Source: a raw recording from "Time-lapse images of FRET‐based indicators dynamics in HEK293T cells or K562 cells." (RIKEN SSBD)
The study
Clustered protocadherins are cell-surface adhesion proteins involved in neuronal self-recognition. The authors test FRET indicators of their binding between cells, comparing original with optimized linkers and matched with mismatched protocadherin pairs.

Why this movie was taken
It is one of several recordings of a matched pair with optimized linkers. Two separately transfected populations were mixed and imaged live 24 h later. One carries mTurquoise2 (donor) in EC1, the other Venus (acceptor) in EC5, of a mouse γB2 chimera with EC2-EC3 from γA3, lacking the intracellular domain. Top panel, cyan: donor, 405 nm excitation. Bottom, yellow: Venus excited directly at 515 nm, not a FRET channel. Both show the same 27.6 x 7.2 µm field, one confocal plane, 60x. 60 frames, about 1.04 s apart, 0 to 61.4 s. Between frames 10 (9.3 s) and 11 (10.4 s), a brief full-power 515 nm pulse was aimed at an undrawn 2.8 µm circle, centred about 16% from the left and 52% from the top of each panel. Lightly smoothed, enlarged 3x (0.046 µm per pixel); fixed linear contrast per channel; no drift or fading correction. Temperature unknown.

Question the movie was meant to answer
Does donor or acceptor signal at the contact change after the pulse, where, and how does it evolve?

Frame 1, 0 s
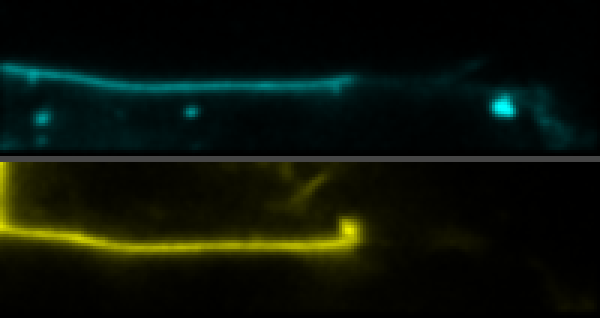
Two HEK293T cells are held together by protocadherin chimeras binding across their contact. In other work, clustered protocadherins bind antiparallel in trans through EC1-EC4, with EC1 meeting the partner's EC4 and EC2 meeting EC3. That arrangement should bring the donor's mTurquoise2 in EC1 close to the other cell's Venus in EC5, so some donor energy may pass to Venus and leave the donor dimmed. Proteins on one cell also associate in cis, which can build trans-bound molecules into a lattice. Without the intracellular domain, extracellular binding should be the main force gathering them.

The contact is already established: donor and Venus follow the same line for about 16 µm and end together, while the donor cell's membrane beyond it is much dimmer. This supports trapping by matched binding. The donor cell probably lies below the contact, where donor puncta without Venus suggest intracellular vesicles. The Venus cell probably lies above; its bright, donor-free side border may be a contact with another Venus cell.

This is the baseline before the pulse. Destroying Venus locally should brighten donor there if FRET was occurring, and any Venus return would report exchange along the contact. Donor intensity alone cannot yet reveal FRET.

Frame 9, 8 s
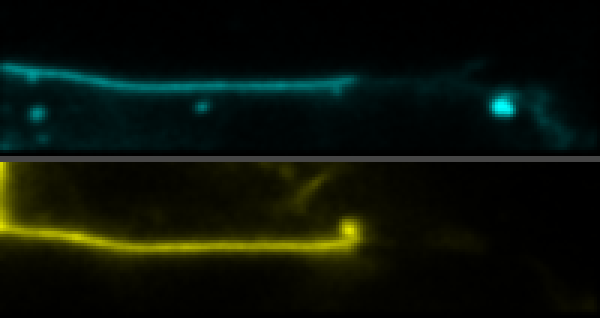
The protocadherin contact is at steady state before the pulse: donor and Venus hold the same line and the same ends over 8 s, and the membranes barely move. Donor brightness is steady to within 1-2%, while Venus slips by about 5% evenly along the contact, as routine imaging would cause. The trans-bound molecules therefore show no local gathering or loss. Individual molecules could still be swapping in and out, because uniformly labelled exchange would be invisible. With so little background change, a local change after the pulse should stand out.

The donor cell's interior is more active. One punctum below the contact creeps about 0.5 µm, mostly along the contact toward its free end, then dims, probably by leaving the focal plane. Another near the opposite end shifts slightly the other way, while the largest stays put, so this is not stage drift. Independent movement supports vesicles, probably secretory or endocytic. Motor runs are typically several times faster, so confined diffusion or intermittent transport fits better. Neither vesicle visibly reaches the contact.

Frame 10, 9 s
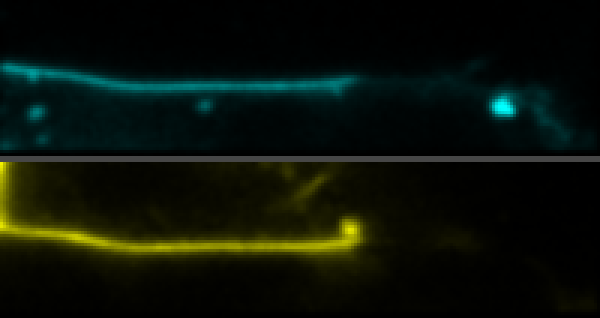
The protocadherin contact stays at steady state in this last view before the pulse. Donor and Venus still follow the same unbroken line to the same free end, and neither shows a change beyond frame-to-frame flicker. Any loss or gain between existing molecules and the rest of the membrane is therefore balanced, or too slow to see in one second. The pulse will fall on the sloping stretch of contact, where both labels are present and Venus includes a slightly brighter patch, possibly a denser cluster or a fold of membrane. Because donor and Venus are both stable there, an abrupt change in the next frame could be assigned to the pulse rather than to a trend already under way.

In the donor cell, the small punctum under the middle of the contact shifts by only about 0.1-0.2 µm, consistent with the slow vesicle movement already noted.

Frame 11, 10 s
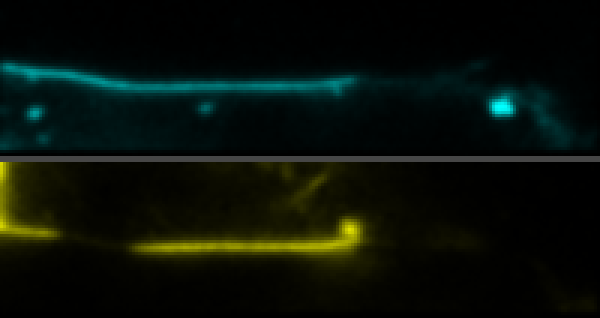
MTurquoise2 brightens on the sloping stretch of the contact as soon as the pulse destroys its Venus partner, so donor energy had been passing from one cell's protocadherins to the other's. Donor there rises about 15% within this one frame, roughly ten times the earlier flicker, while the unbleached contact toward the free end stays within 1%. That corresponds to an apparent FRET efficiency near 13%, a lower limit because some Venus survives. It places many EC1 donors within FRET range, under about 10 nm, of Venus in EC5, as antiparallel trans binding predicts.

Cyan proteins can also brighten after 500-514 nm light without any acceptor (PMC3072413). In two recordings of mismatched partners given the same kind of pulse, however, donor shows no clear local rise (0-2%), whereas three other matched recordings rise by about 22-24%. Loss of FRET is therefore the best reading.

Venus falls to about 10% of its earlier level, leaving a gap about 3.9 µm wide at half depth. The pulse also dims the short stump at the contact's far end by about 15%, but the rest toward the free end only by a few per cent. The gap's edges are graded over about 1.3 µm, so one frame cannot show whether molecules are mobile. The donor line runs unbroken through the gap, so the cells remain joined there.

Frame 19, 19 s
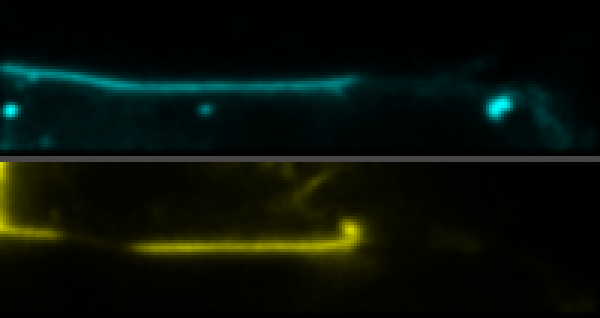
The FRET loss is lasting, and the Venus-tagged protocadherins along the contact are barely exchanging. Donor in the bleached stretch has held about 15% above baseline in every frame since the pulse, with its sides unchanged, so the quenching partners have not been restored. Venus there creeps from about 10% to 12-13% of its earlier level in the first four seconds, then stops. A tiny mobile pool, or a few molecules leaving a dark state, could explain that small return.

The gap keeps its width, about 3.9 µm at half depth, and its edge toward the free end has not broadened in 8 s. Freely diffusing membrane proteins, typically around 0.1 µm²/s or faster, would have spread over a micrometre by now. This fits molecules held by trans binding, probably within a cis lattice; protocadherin γB4 lacking its intracellular domain forms such ordered arrays between HEK293 cells (PMC11830823). It cannot be taken as proof, because bleached Venus also fails to return in recordings of mismatched partners.

Inside the donor cell, the bright vesicle near the contact's far end makes a short run: it moves about 0.4 µm by 12 s and 0.7 µm more by 13-14 s, away from the free end, and brightens as it goes. The largest compartment elongates, possibly two vesicles abutting.

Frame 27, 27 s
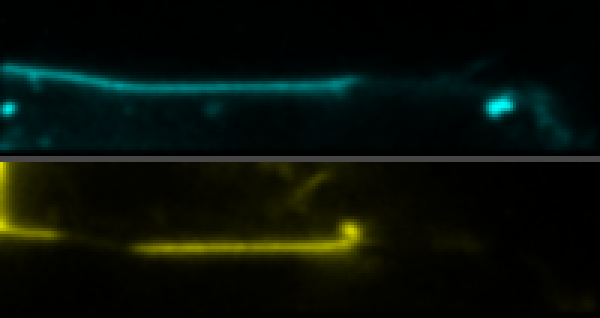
The Venus-tagged protocadherins remain locked in place and the donors facing the gap remain unquenched. Seventeen seconds after the pulse the bleached stretch is still about 3.9 µm wide at half depth, with no further filling from the sides or middle. An unspread edge implies a diffusion coefficient below roughly 0.01 µm²/s, far slower than free membrane proteins. Little unbleached Venus is arriving from unbound membrane or vesicles either, although the dim pool outside the contact could supply few molecules. Donor in the gap stays about 14-15% brighter than before, relative to the rest of the contact, as expected if its acceptors stay dark.

In the donor cell, a small stub that has sat on the unbleached contact near its far end since the start lengthens by a few tenths of a micrometre from about 20 s, just after a diffuse patch appears beside it. It carries no visible Venus, so it is probably a donor-membrane fold, tubule or docked vesicle; nothing visibly detaches. The middle vesicle creeps about 0.3 µm toward the free end and dims, while the largest compartment's long axis turns, consistent with two abutting vesicles.

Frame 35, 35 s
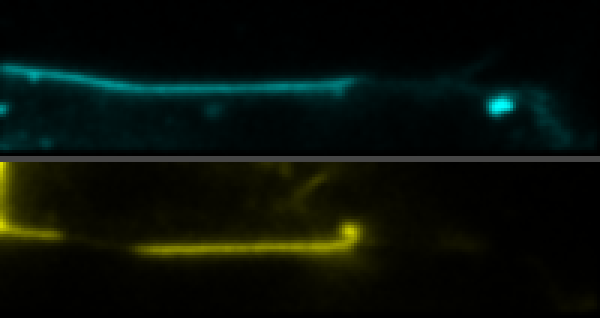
The Venus-tagged protocadherins still do not repopulate the bleached stretch, and its donors stay about 13% brighter than before relative to the rest of the contact. At 25 s after the pulse the gap remains about 3.9 µm wide at half depth, and its edge toward the free end has not spread. The longer wait tightens the limit on diffusion to a few thousandths of a µm²/s or less, consistent with trans-bound molecules held in a slow-exchanging assembly. Unbroken donor across the gap shows that losing Venus fluorescence has not loosened the adhesion. The contact is beginning to bend as a unit, its middle bowing about 0.1 µm toward the donor cell in both labels.

The donor cell's inward spur shortens after about 31 s into a compact bud still attached to the contact, with no vesicle seen leaving. A fold or tubule being drawn back fits this, though it could also have tilted out of focus. The bright vesicle near that end shifts about 0.3 µm away from the contact's free end, partly leaving the field, so its dimming is not loss of cargo. The largest compartment becomes rounder, while the middle vesicle stays put.

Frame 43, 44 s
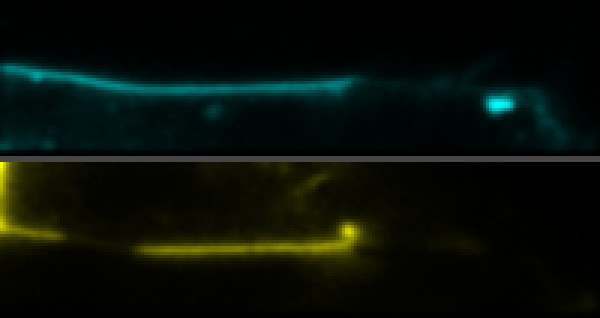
The Venus-tagged protocadherins stay locked in the contact: 34 s after the pulse, the bleached stretch keeps its width and faint trace. Neither sideways diffusion nor delivery has visibly replaced the bleached molecules. Donor in the gap is still about 12% brighter than before relative to the rest of the contact, so FRET has not been restored. The slow easing from 15% probably reflects routine imaging: donor fades slightly everywhere, and outside the gap gradual Venus bleaching partly offsets this by unquenching it. Donor mobility itself remains unmeasured, because donor was not bleached in a pattern.

Traffic in the donor cell continues beside this stable adhesion. The bright vesicle near the contact's far end reverses and runs inward: it re-enters from the edge of the field at 37 s, lies over 1 µm nearer the contact's free end as a diffuse patch a second later, and fades further along the same path by 39-40 s. A speed above 1 µm/s with progressive defocus fits motor-driven transport out of the focal plane, although the dim later patches are harder to link. The membrane bud remains attached, and the largest compartment lengthens slightly along the contact by 44 s, consistent with two abutting vesicles turning or shifting.

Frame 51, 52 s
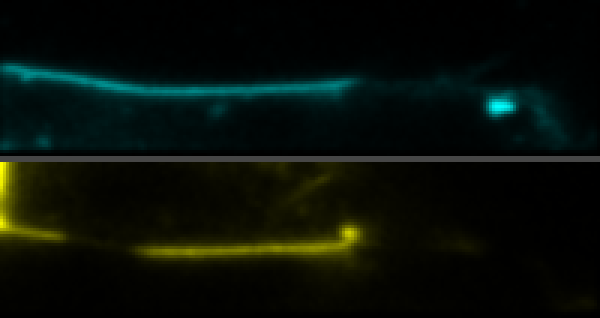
The Venus-tagged protocadherins remain locked in the contact: 42 s after the pulse, the bleached stretch keeps its width, with no visible refilling. Donor in the gap stays about 11% above its earlier level relative to the rest of the contact, so the acceptors there are still missing although adhesion persists. The whole contact meanwhile moves gently: its middle has bowed about 0.2 µm toward the donor cell since the start, and the gap has shifted nearly 0.2 µm toward the free end without widening. Molecules that do not exchange with neighbours can thus be carried together with their membranes. The Venus cell's side border brightens by over a third even as the contact fades, probably because it is edging into view as the cell shifts.

The donor cell's bud is more mobile than the adhesion it touches. After holding still until about 47 s, it shifts roughly 0.5 µm away from the contact's free end, mostly within a couple of seconds, while neighbouring Venus does not follow. This favours a vesicle or tubule sliding just beneath the contact over a retracting fold, since a fold made of trans-bound membrane should be anchored; fusion is not shown.

A deeper vesicle brightens from about 51 s, probably entering focus, and the middle one creeps about 0.2 µm toward the free end. In the Venus cell, a faint oblique strand lengthens by about 1 µm by 47 s, perhaps a membrane fold or thin process coming into the plane. None of this visibly delivers Venus to the gap.

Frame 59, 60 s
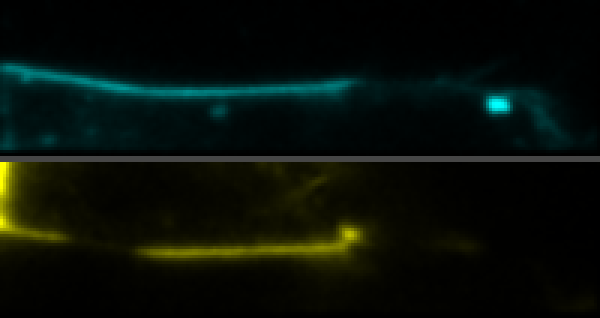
The Venus-tagged protocadherins remain locked in the contact. About 50 s after the pulse, the bleached stretch keeps its width, and its edge toward the free end is no broader than at first, so lateral diffusion is below about 0.001 µm²/s and delivery from elsewhere adds nothing visible. Trans-bound molecules in a cis-linked assembly remain a likely explanation. Yet bleached Venus also stays put in recordings of mismatched partners, so cis association, binding to another Venus cell or some other restraint may contribute. The specific evidence for matched trans binding is the donor: it is still about 10% brighter in the gap than before relative to the rest of the contact, a rise the mismatched recordings lack. Adhesion outlasts Venus destruction, with the donor line unbroken. The slow bowing toward the donor cell continues, reaching about 0.25 µm.

The donor cell's traffic is faster than the adhesion's slow bending. A round vesicle enters from the edge of the field at 54 s and by 55 s lies about 2 µm beneath the contact's far end. By 56 s only a fainter patch lies about 1 µm nearer the free end, possibly the same vesicle in a motor-speed run while defocusing. The middle vesicle stays put, and the largest compartment becomes more compact.

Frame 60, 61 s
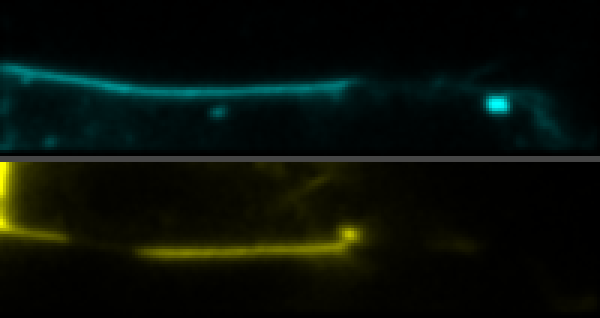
The protocadherin contact does not visibly change in this last second. About 51 s after the pulse, the Venus-tagged molecules still leave a bleached stretch about 3.9 µm wide at half depth with only a faint trace inside, while the donor line crosses it unbroken.

Across the movie, both answers are therefore clear. Venus was lost abruptly and locally, with only a trace returning in the first seconds. mTurquoise2 rose by about 15% in the same place and the same frame, stayed raised, and ended about 9-10% above its starting level relative to the rest of the contact. Acceptor loss unquenched the donor, so matched molecules on the two cells had been close enough for energy transfer. The partial decline of the donor rise without Venus return probably reflects donor fading and slight movement of the contact, not restored binding. The lack of Venus exchange fits molecules held in a trans-bound, cis-linked assembly, though immobility alone is not specific to matched binding.

In the donor cell, the middle vesicle and largest compartment stay put.

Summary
Two HEK293T cells adhere through protocadherin chimeras that bind across their contact. From 0 to 9 s, donor and Venus follow one line about 16 µm long, far brighter than the donor membrane beyond it, as expected if matched binding traps both proteins. By 10 s, the pulse has cut Venus to about 10% over a stretch 3.9 µm wide at half depth, and mTurquoise2 in that stretch brightens by about 15% in the same frame. The donor still spans the gap, so the cells stay joined there. To 61 s, Venus regains only a trace (10% to 12-13%, in the first few seconds), the gap keeps its width, and its free-end edge does not spread. This fits trans-bound molecules, probably held in a cis-linked array like that reported for γB4 without its intracellular domain (PMC11830823), but Venus is equally static in recordings of mismatched partners, so immobility alone does not prove matched binding. The assembly is not rigid: the middle of the contact bows about 0.25 µm toward the donor cell, mostly after 20 s. Unbleached Venus dims by a quarter or more, probably from imaging. Donor vesicles creep or occasionally run at around 1 µm/s, and a small stub on the contact, present from the start, lengthens at about 20 s, shrinks to a bud after 31 s and slides 0.5 µm after 47 s.

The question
The movie answers this. Venus falls abruptly between 9 and 10 s, centred on the targeted stretch with a weaker loss (about 15%) on the short stump beside it, and does not recover meaningfully by 61 s. Donor rises about 15% at 10 s, only where Venus was lost; the contact toward the free end stays within about 1%. The rise holds near 15% to 19 s, then eases to about 10% by 61 s without Venus returning, probably through donor fading and slight movement of the contact. The apparent FRET efficiency is about 13%, a lower limit because some Venus survives. Light-induced brightening of the donor itself is possible in principle (PMC3072413), but two mismatched recordings show no clear local rise (0-2%), while three other matched recordings rise by about 22-24%. The donor change therefore reports matched trans binding. Exchange slower than a minute, and donor mobility, remain unmeasured.

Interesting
1. The bleached gap shifts about 0.24 µm toward the free end between 10 and 61 s, keeping its width, as the contact bows and the free end stays in place. The adhesion may be carried as one sheet by membrane or cortical movement. Moderate confidence; focus or cell tilt could contribute. Test: bleach several stripes, track them in z-stacks, and inhibit actomyosin.

2. Venus forms a bright knob at the contact's free end that becomes smaller by 61 s, while donor is not similarly enriched. The Venus cell may curl surplus membrane there, or hold unpaired protein. Low to moderate confidence. Test: three-dimensional imaging with a membrane dye, and swapped fluorophores.

3. Donor vesicles carry no visible Venus, and the bud slides beside immobile Venus. Donor protein may therefore traffic without pulling out its partner. Low confidence, since acidic compartments could quench Venus and a minute is short. Test: longer imaging with acid-resistant tags, surface-pulse labelling and endocytosis inhibitors.

